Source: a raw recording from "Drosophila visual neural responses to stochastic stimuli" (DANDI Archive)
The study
The authors altered ion channel expression in single cell types of the fly's motion-detection circuit to ask how the timing of excitatory and inhibitory inputs affects the speed tuning of motion detection. Direction-selective T4 cells (light edges) receive excitation from Mi1 and Tm3 and inhibition from Mi4 and CT1.

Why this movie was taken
It is one of many recordings collected to measure the responses of individual cell types to visual stimuli, in control and manipulated flies. This is a control female (Mi4_GC6f, no manipulation listed). Mi4 neurons in the optic lobe of a living fly express GCaMP6f, which brightens as calcium rises; two-photon excitation at 930 nm. One fluorescence panel, no labels; scale not recorded. The clip is an excerpt (raw frames 9413-10192 of 11577), 4 raw frames averaged per movie frame, about 0.31 s apart, 0 to 59.69 s at the stated 13 Hz (a series header says 3 Hz, taken to be an error). Visual stimuli were used in the session, but what was shown during this clip, and when, is not stored. Frames appear already motion-corrected, so black margins or jumps may occur; no bleaching correction; fixed contrast, 1 px smoothing, enlarged 2x. Horizontal stripes or uniform flicker are probably stray stimulus light. The clip was not chosen for its content and may be uneventful.

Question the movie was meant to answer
Does Mi4 fluorescence change over time during a session with visual stimuli, and if so where and with what time course?

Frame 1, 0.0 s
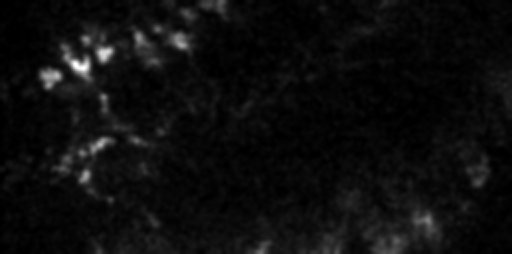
Mi4 neurons are columnar cells of the fly's medulla, roughly one per column, so the population tiles visual space. From other work, each has a cell body in the medulla cortex and a neurite running through the layers, with arbors in several of them. In layer 10 Mi4 releases GABA onto T4 dendrites. Mi4 depolarizes to light increments with slow, sustained kinetics, so its inhibition can lag and outlast the faster excitation from Mi1 and Tm3, helping T4 prefer one direction and a range of speeds. GCaMP6f reports the calcium side of this in an unmanipulated fly: which arbors respond, and how quickly they rise and decay.

At the start, calcium-indicator signal is concentrated in a row of compact, separate clumps, probably Mi4 arbors of neighbouring columns cut in one medulla layer. Thin beaded processes below them are probably neurites and finer branches, while the dim patches along the opposite side could be arbors of another layer or somata; the layers cannot be assigned with confidence. The clumps differ in brightness, but a single frame cannot separate higher calcium from more indicator, denser membrane or better focus. Whether these cells are resting or responding is therefore still open.

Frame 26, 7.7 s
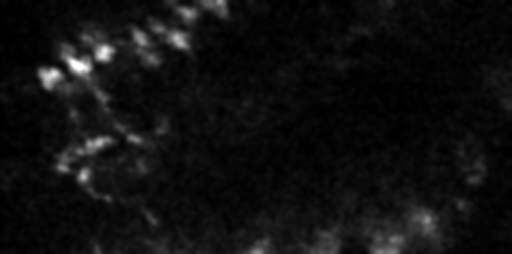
The Mi4 arbors brighten together here, the first candidate for a shared calcium rise. For the first five seconds or so the clumps keep their outlines; the round clump dims by about a third from 2.5 to 5 s, while the beaded branch below brightens by about half from 2 to 5.5 s. Between 5.8 and 6.8 s most of the row then rises by about half, the round clump most, and the opposite-side patches rise too. At 6.2 s the V-shaped clump already gains about a fifth with its notch still open, as light-driven depolarization of the population could do. A change of shape follows: by 7.7 s the V has filled in and the process beneath follows a straighter path. GCaMP changes brightness rather than branch geometry, so the brain has probably also shifted slightly in depth, perhaps through muscle or gut movement. Movement therefore accompanies the brightening and may supply part of it, but need not supply all.

The new plane is informative about anatomy: a neurite now runs almost continuously from the V-shaped clump to the beaded branches below. This supports the idea that these are arbors of one columnar cell type at different medulla depths, although overlapping neighbours remain possible.

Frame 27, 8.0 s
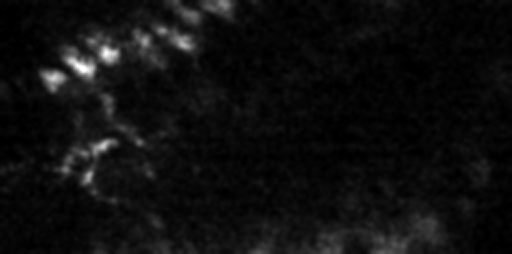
The Mi4 clumps stay about a third brighter than before 6 s, so the shared rise persists, while the tissue moves again, probably back toward the depth it held before the shift. Within about 0.3 s the process below the clumps regains a bend and loses its visible link to the V-shaped clump, and the patches on the opposite side blur and dim. A calcium change would alter the brightness of fixed arbors, not reroute a neurite, so movement of the brain through the thin optical section explains the change of layout. The clumps' steady excess through that change is less easily blamed on one particular depth, though it does not prove raised calcium.

The thin process joining the beaded branch to the bright bead below it, visible since the start but faint at 7.4–7.7 s, is clear again, so these are probably parts of one arbor rather than separate boutons. Conversely, the neurite's upper end now stops short of the clumps, so the connection seen at 7.7 s remains plausible but could have been an overlap with a neighbouring cell.

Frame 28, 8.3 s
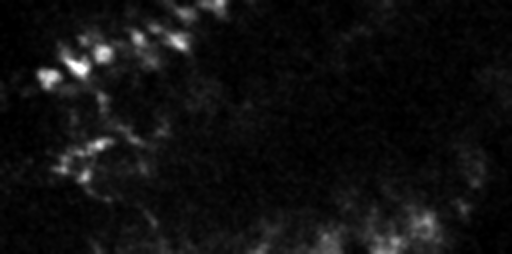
The Mi4 arbors remain about a third brighter than before the movement while the tissue settles closer to its earlier depth. The clumps, neurite and beaded branch all shift together by a small amount, the V-shaped clump regains its notch, and its neighbour rounds up. Because the outlines are nearly back but the brightness is not, a shared calcium rise that outlasts the movement is a reasonable reading; a small remaining depth offset could also do it. The patches on the opposite side sharpen and brighten within one step, which looks more like a return to focus than Mi4 cells becoming active.

The branch below now resolves into a chain of swellings. These could be varicosities, where fly neurons often concentrate synapses, though this label marks calcium indicator and not release sites. The thin link from this branch to the bead below is still traceable, which supports one continuous arbor.

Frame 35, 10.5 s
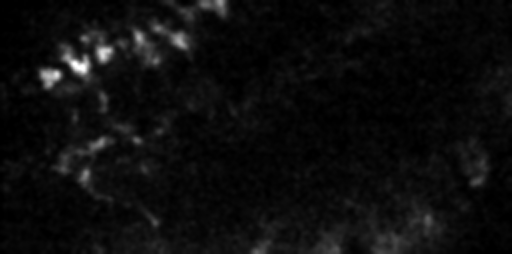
The Mi4 population loses signal together over about two seconds: the row of clumps falls by nearly a fifth, the round clump by about a quarter and the beaded branch by about 40%, and the opposite-side patches fade too. Outlines are back to their earlier form by 8.6–8.9 s, when the row is still about a fifth to a third above its earlier level, so much of the decline happens in nearly fixed arbors. That is what falling calcium after a shared rise would look like, and the pace suits a sustained signal better than one brief transient. A slow drift in depth remains possible: the round clump becomes notched, and the ring-like profile beyond the patches, already faintly present in the first seconds, strengthens by the end.

The ring has a dim centre, as a cell body would if its nucleus excludes GCaMP6f, so it may be a soma; a cross-section of an arbor is also possible. Below the beaded branch, the thin process is now easier to follow from the bead to a small swelling, supporting one continuous neurite there.

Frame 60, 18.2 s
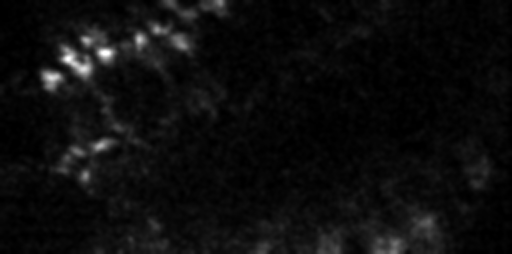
The Mi4 arbors rest until about 17.5 s, keeping their layout while the clumps lose roughly a fifth of their signal by 15–16 s. The ring-like profile is clearest at 14.2–14.8 s and drops to a third of that within 0.3 s, by 15.1 s, while the opposite-side patches fall with it. Calcium could hardly fall that fast, so a small depth shift is more likely there. The round clump's dip near 14 s may share that cause or be a separate calcium change.

At 17.8 s most of the row brightens by about a fifth in one step, while the V-shaped clump keeps its outline. By 18.2 s the tissue has moved decisively: the V fills along one arm, fainter neighbouring arbors sharpen, and the neurite runs obliquely from that clump toward the beaded branch while the fine process below largely disappears. As near 6.2 s, shared brightening slightly precedes the main change of shape, so calcium may rise with the movement; early depth drift is the alternative. The view resembles that at 7.7 s, so the brain probably revisits a similar depth. The neurite's renewed link to the clump strengthens the case for one continuous columnar cell, though overlap remains possible.

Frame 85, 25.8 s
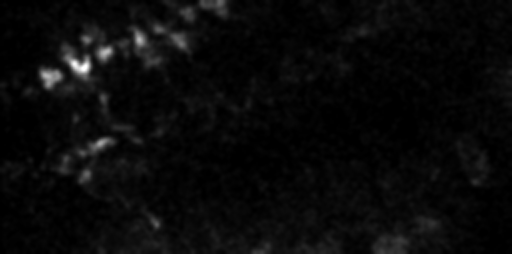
The Mi4 arbors reach the peak of a second shared brightening at 19.1–19.4 s, after their outlines have already returned. The V-shaped clump has its notch back by 18.8 s, yet the row continues rising to over 40% above its resting level at 19.1 s and then falls back by about 20.6 s. Compared with resting frames of the closest outline, the row is still some 25–30% brighter at the peak. A calcium rise in the population, decaying over about 1.5 s, explains this better than the movement alone, though a small depth offset or a change in light reaching the arbors could contribute.

The layout then holds while the whole row declines slowly to 25.8 s. The round clump loses most, but the V-shaped clump falls too, by about 30% from its peak, so this is not one column dimming alone. The opposite-side patches fade as well. At 19.4 s the neurite visibly joins the V, strengthening that link; however, it continues obliquely past the tip of the beaded branch, so the suggestion that it feeds that branch remains unproven. The ring-like profile nearly vanishes at 20.6–22.2 s and returns as a dim-centred oval, consistent with a soma moving through focus.

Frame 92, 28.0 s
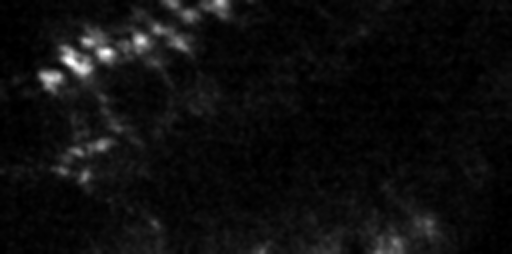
The Mi4 arbors dim together near 26.5–26.8 s and then brighten together before the tissue moves. From the trough to 27.4 s the row regains nearly half its trough level with its outlines unchanged: the end clump, the V-shaped clump and the round clump all rise. A shared calcium rise would do this. The preceding dip, however, includes the beaded branch and opposite-side patches, so a change in light reaching or leaving the tissue, or slight depth drift, could be involved.

The change of shape follows at 27.7–28.0 s, when the row reaches about one and a half times its resting level. The V fills along one arm, its fainter neighbours brighten, the neurite runs more obliquely and the beaded branch breaks into separate swellings. This is the third such change, after those near 7 s and 18 s; three events cannot establish a rhythm. Repeated body or gut movement is likely, and movement triggered by a stimulus is also possible. Opposite-side patches brighten as the probable soma stays dim, so not every structure takes part, as expected of either a depth shift or a weaker response in the soma. A thin process newly visible beneath a farther clump may be another column's neurite.

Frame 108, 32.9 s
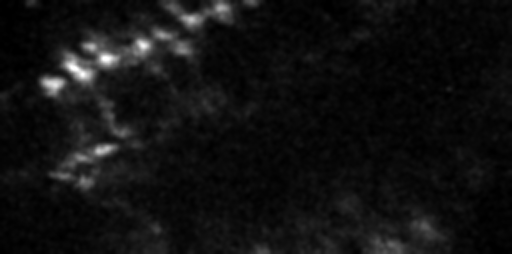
The Mi4 arbors return to their earlier outlines by 28.3–28.9 s while still 30–40% brighter than at rest, and dim over the next second, so again the shared brightening outlasts the movement. They hold their layout until about 31.1 s and then move again. At 31.7 s the row jumps by about a quarter as the V-shaped clump changes, and at 32.0 s clumps and branches are smeared along a similar direction, as if the tissue moved during the averaged frame. At 32.3 s the V briefly has its notch again, with the row about 40% brighter than in resting frames of similar outline. This is among the better hints of raised calcium so far, since neither smear nor the filled-in view explains it, though an unseen depth difference still might. By 32.9 s the V has filled along one arm and its fainter neighbours have sharpened, much as at 28.0 s. This movement comes only about 4 s after the third began, which fits irregular body or gut movement rather than a rhythm.

The beaded branch is brighter than in the 28.0 s view. Calcium could contribute, but the neurite also follows a different course, ending in a swelling near the branch's tip, so the section probably differs. A gap still separates them, leaving their connection unproven.

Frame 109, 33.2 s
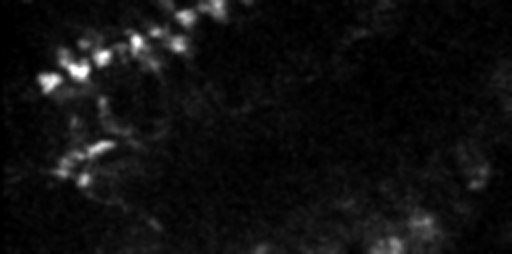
The Mi4 arbors snap back toward their earlier depth within about 0.3 s, the second such return in this bout after the one at 32.3 s. The row loses about a tenth of its signal but stays well above its resting level, so a raised calcium level may persist through the back-and-forth, although movement cannot be excluded. The V-shaped clump regains its notch, its faint neighbour dims by nearly half, the neurite becomes more upright, and the fine process below the bead reappears. Opposite the arbors, the probable soma returns as a dim-centred profile. GCaMP6f decay could dim a neighbour, but it could not restore this whole layout at once.

The neurite's upper end again stops short of the clumps. At its lower end, the swelling that looked like an ending at 32.9 s has weakened, and a faint process continues past the tip of the beaded branch. That favours a neurite running on toward other layers rather than one ending beside this branch, though a crossing neighbour could look the same. The faint process beneath a farther clump is also clearer and curves downward, which fits a neurite from another column.

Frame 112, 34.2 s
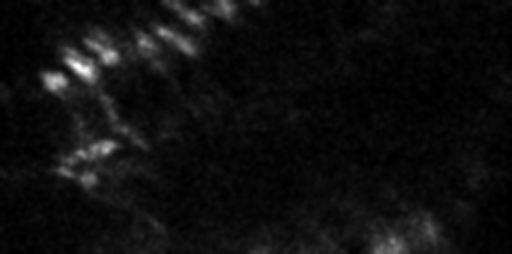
The Mi4 arbors are displaced again almost as soon as they had returned, within one bout of movement, probably of body or gut, that began near 31.4 s. The row loses about a fifth of its signal in one step at 33.5 s, while most outlines are still sharp and the process below the clumps already reaches toward the V-shaped clump. So abrupt a fall is more likely a depth change than calcium, though both are possible. The V's notch is gone by 33.8 s, and by 34.2 s several clumps are drawn out into parallel oblique streaks while the probable soma and the fine process below fade.

Smearing during the averaged frame probably contributes, but the end clump stays compact, so the streaks may partly be arbor processes running along the columns in a different plane. The beaded branch looks dimmer but keeps nearly all its summed signal, which is spread over a wider area, so blur rather than falling calcium explains its appearance. The neurite again runs from near the V-shaped clump past the beaded branch, further supporting a course toward other layers.

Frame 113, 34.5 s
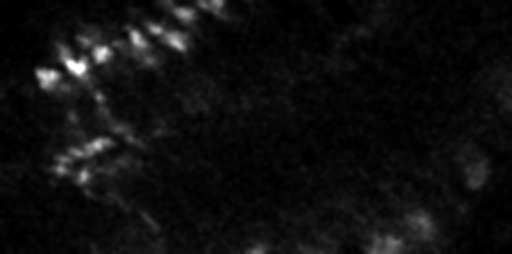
The Mi4 arbors spring back toward their earlier depth within about 0.3 s, again without a separable calcium response. The V-shaped clump regains its notch, the probable soma reappears as a dim-centred profile on the opposite side, and the fine process below the bead is again traceable over a long stretch. Several clumps look brighter, but they also become more compact. Refocusing and less smear would concentrate their signal, so a modest calcium rise is possible but not needed.

One long streak farther along the row resolves into two spots, and the round clump separates from a faint spot in line with it. The streaks at 34.2 s therefore probably owed more to blur joining neighbouring profiles than to continuous arbor processes, although the V's oblique arm persists. The neurite now carries a distinct swelling just below the V, with only a faint link above it, and still passes the beaded branch's tip, consistent with a course toward other layers.

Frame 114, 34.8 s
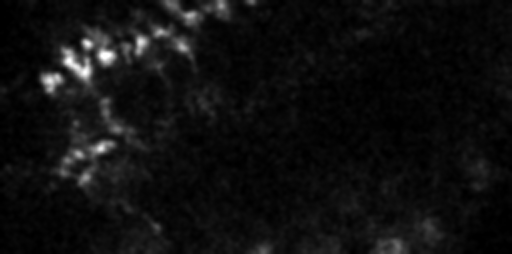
The Mi4 arbors are still moving through the optical section, so the 34.5 s return did not end the bout, and no calcium response can be separated from it. The whole layout shifts slightly within about 0.3 s. The V-shaped clump opens into two sharp arms, the end clump becomes lobed, and the beaded branch breaks into distinct swellings. A faint neighbour becomes a bright, compact spot and the round clump brightens. Calcium could contribute to either, but new profiles appearing elsewhere at the same moment favour a change of depth with less smear.

This plane shows that the V's long arm is a real arbor branch, not just blur. Thin processes now curve down beneath two farther clumps, strengthening the case that neighbouring columns each send a neurite inward, as expected for a columnar cell. On the opposite side, one patch fades while another gains a dim centre, so it too may be a soma.

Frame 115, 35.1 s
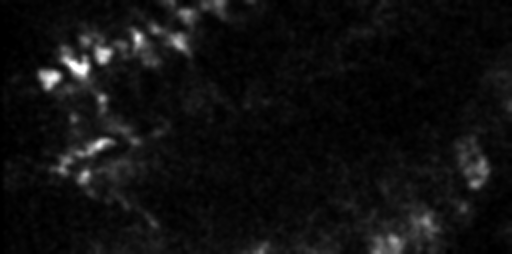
The Mi4 tissue shifts depth again within about 0.3 s. The clumps return to nearly their resting outlines, and the row drops by about a seventh but remains about 15% brighter than resting frames of matching outline, so a modest calcium elevation could still be present. The V-shaped clump keeps a bright base while its long arm dims at the far end, the compact spot beside it fades and the end clump loses its lobes; these changes of outline fit movement. The tissue has not simply returned to its former plane, however. The probable soma appears as an oval with a brighter, speckled edge, brighter than at any earlier time, and a diffuse patch of fine processes has strengthened beside the bead. Parts of the section therefore probably lie at a new depth.

The swellings of the beaded branch rejoin into a nearly continuous process, so they are probably varicosities on one neurite. The main neurite again passes its tip to a separate swelling, with a faint fragment beyond, consistent with a course toward other layers. The curved processes under the farther clumps are mostly lost from this section. The patch that gained a dim centre at 34.8 s has filled in, leaving its identity as a soma less certain.

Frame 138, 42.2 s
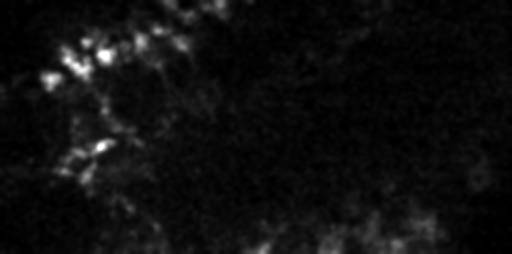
The Mi4 arbors come to rest at a slightly different depth from before the bout. From about 36 to 41 s the clumps hold outlines close to the earlier ones at near-resting brightness, but below them a fine process doubles in signal by 38 s and a curved process stays visible beside the bead at about twice its earlier level, while the probable soma remains strong. The movement has therefore left a lasting change, more likely tissue settled at a new depth or tilt than sustained calcium, because new profiles have appeared.

The probable soma weakens from about 40.5 s, but most of the change comes in one step between 41.8 and 42.2 s, when it collapses to a faint ring. In that step the row brightens by about a quarter and the V-shaped clump's arm returns, as does a thin neurite beneath a farther clump. This is another abrupt movement with a shared brightening, to which calcium may contribute. Before it, the round clump, dim and notched at 36.3–37.2 s, had brightened gradually from about 37.5 s by half or more; slow Mi4 calcium or gentle depth drift could do this, since its signal also changes with depth.

The short link from the beaded branch to the bead is clear again, supporting one branched arbor.

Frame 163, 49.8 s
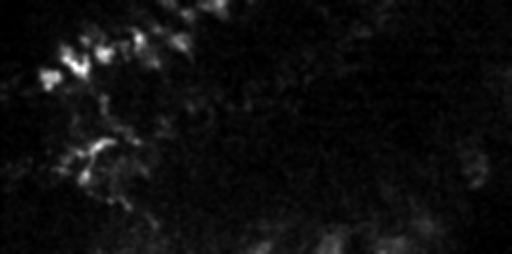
The Mi4 population shows a sustained shared brightening from 42.5 to 44.3 s, one of the clearer candidates for raised calcium. The row stays about half above its resting level for roughly 2 s and falls back by 45.5 s, while the beaded branch and neurite brighten with it. The V-shaped clump fills in at 43.4 s, so movement takes part, but at 43.1 s its notch is open and its outline closely matches resting frames while the row is still nearly 30% brighter. The plateau and decay would suit Mi4's sustained kinetics. The probable soma almost vanishes at 43.4 s and is back by 44.6 s, opposite to the arbors, so depth changes too, and a small offset could raise the clumps without altering their outlines.

From 46 s the layout holds. The round clump and the rest of the row dip near 46.5 s and recover by about 48 s. The neurite fades, and the opposite-side patches also fade by 49.8 s, so a small depth offset may remain. The fine and curved processes beside the bead persist, which shows that the tissue has not gone back to its position before the bout.

The link from beaded branch to bead now persists throughout, further supporting one branched arbor.

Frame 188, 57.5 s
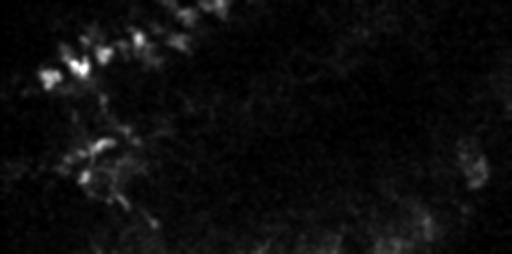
The Mi4 population brightens together again, as in the earlier episodes, and movement accompanies it as before. At 51.4 s the probable soma briefly brightens alone and fades by 51.7 s as the arbors rise. Between 51.4 and 52.3 s the row gains about a third: the spot beside the V-shaped clump roughly doubles, the round clump rises by about 40% and the V by up to a fifth, while the end clump stays within its own slow fluctuations. The opposite-side patches also rise steeply. Light-driven depolarization could do this, but a thin neurite appears beneath a farther clump, so the section has shifted too. Outlines are nearly back by 52.9–53.5 s while the row is still about a fifth brighter than matched resting frames, and it reaches rest by 54.5 s. That delayed decay is the best support for a calcium contribution.

By 53.5 s the neurite joins the V, and by 55.1 s the soma has almost vanished, returning from 56.3 s. The V then keeps a bright base but a dimmer long arm, while the round clump and opposite-side patches stay weaker. Such uneven change within one arbor favours a small lasting depth offset.

The curved neurite at 52.3 s again supports one inward process per column. The link from beaded branch to bead stays traceable.

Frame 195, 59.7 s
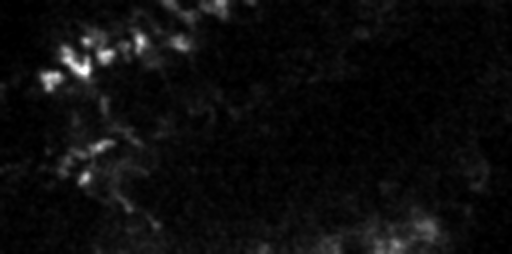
The Mi4 tissue begins another depth excursion as the clip ends, and a shared brightening starts with it. The arbors hold steady until 58.5 s; the probable soma, fading since about 57 s, is a faint ring by 59.4 s, when the V-shaped clump's long arm lengthens and the small spot beside it brightens. In the next step, at 59.7 s, the row gains about a quarter and the opposite-side patches rise with it. A light-driven calcium rise could contribute, but the soma fades first and the beaded branch becomes patchier, a pattern like earlier movements. The clip stops before it can show whether the brightening outlasts the change of shape, as earlier ones did.

The return of the V's arm supports the view that its dimming after 55 s reflected focus more than falling calcium. Over this minute, most movements came with a shared brightening of about a third to a half or more that decayed over one to two seconds, partly after the outlines had returned. That makes calcium rises linked to movement plausible, but without a second, calcium-insensitive marker depth and optical effects remain mixed in, and without stimulus timing none can be called a visual response.

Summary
Mi4 neurons are columnar medulla cells. From other work, they respond slowly and persistently to light increments, behaving as low-pass filters (PMC7069908), and release GABA onto T4 dendrites, where slow inhibition helps set direction and speed preference. GCaMP6f reports their calcium, not that release. Here it fills a row of clumps, probably arbors of neighbouring columns, with thin neurites, a beaded branch and a probable soma.

The arbors held their layout for much of the minute (about 0–6, 8.6–17.8, 20.6–27.4, 29–31, 36–41.8, 45–51 and 54–58.5 s). Between these spells the tissue moved: near 7, 18 and 28 s, in a bout at about 31–35 s, near 42–44.6 and 52 s, and again at the end. Clumps changed shape, neurites appeared or vanished and the soma faded and returned, often within 0.3 s. Calcium cannot redraw branches this way, so the brain moved, probably driven by body or gut. After the 31–35 s bout a fine process and a curved process near the bead stayed stronger, so the tissue did not fully return to its earlier depth.

The row also brightened as a whole at each complete movement, to about 1.4–1.7 times its resting level, and faded over one to two seconds. Part of this outlasted the changes of shape.

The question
Yes, Mi4 fluorescence changes; whether the change is visual stays open. The clearest changes are shared rises of the clump row peaking near 6.6, 19.1, 28.0, 32–33, 42.5–44.3 and 52 s, with a new one starting at 59.7 s. Several begin with outlines nearly intact (6.2, 17.8 and 27.1 s) and several remain after outlines return (19.1–20.0, 28.3–28.9, 43.1 and 52.9–53.5 s), when the row is some 10–30% brighter than resting frames of similar outline. A shared calcium rise that accompanies movement fits this well. It is not proven: a slight depth change can brighten a clump without reshaping it, and in moving fly larvae even calcium-insensitive proteins change in measured brightness (PMC12214772). The probable soma does not follow the rises. Without stimulus times, none can be called a visual response, and the 1–2 s decay is only a rough time course.

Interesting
1. The shared rises come with irregular movements, 4–12 s apart. The fly's activity might raise Mi4 calcium, a stimulus might drive both, or movement might alter the light collected. That rise and movement coincide is fairly certain; the cause is a guess. Film the legs, proboscis and abdomen while imaging a calcium-insensitive second marker, and align events to stimulus times.

2. A branch carries swellings in a chain and a thin process links it to a bead below for most of the minute, suggesting one arbor with varicosities, possibly synaptic sites. One arbor is likely; synapses are untested. Label single Mi4 cells with a presynaptic marker, or compare with electron-microscopy reconstructions.

3. From 2 to 5.5 s the beaded branch brightens by about half while the V-shaped clump is nearly steady and the round clump dims. Arbors in different layers might carry different calcium signals. Confidence is low, since nearby fine processes brighten too and a slight tilt could do the same. Use fast volumetric imaging with a structural marker and compare layers within one labelled cell.

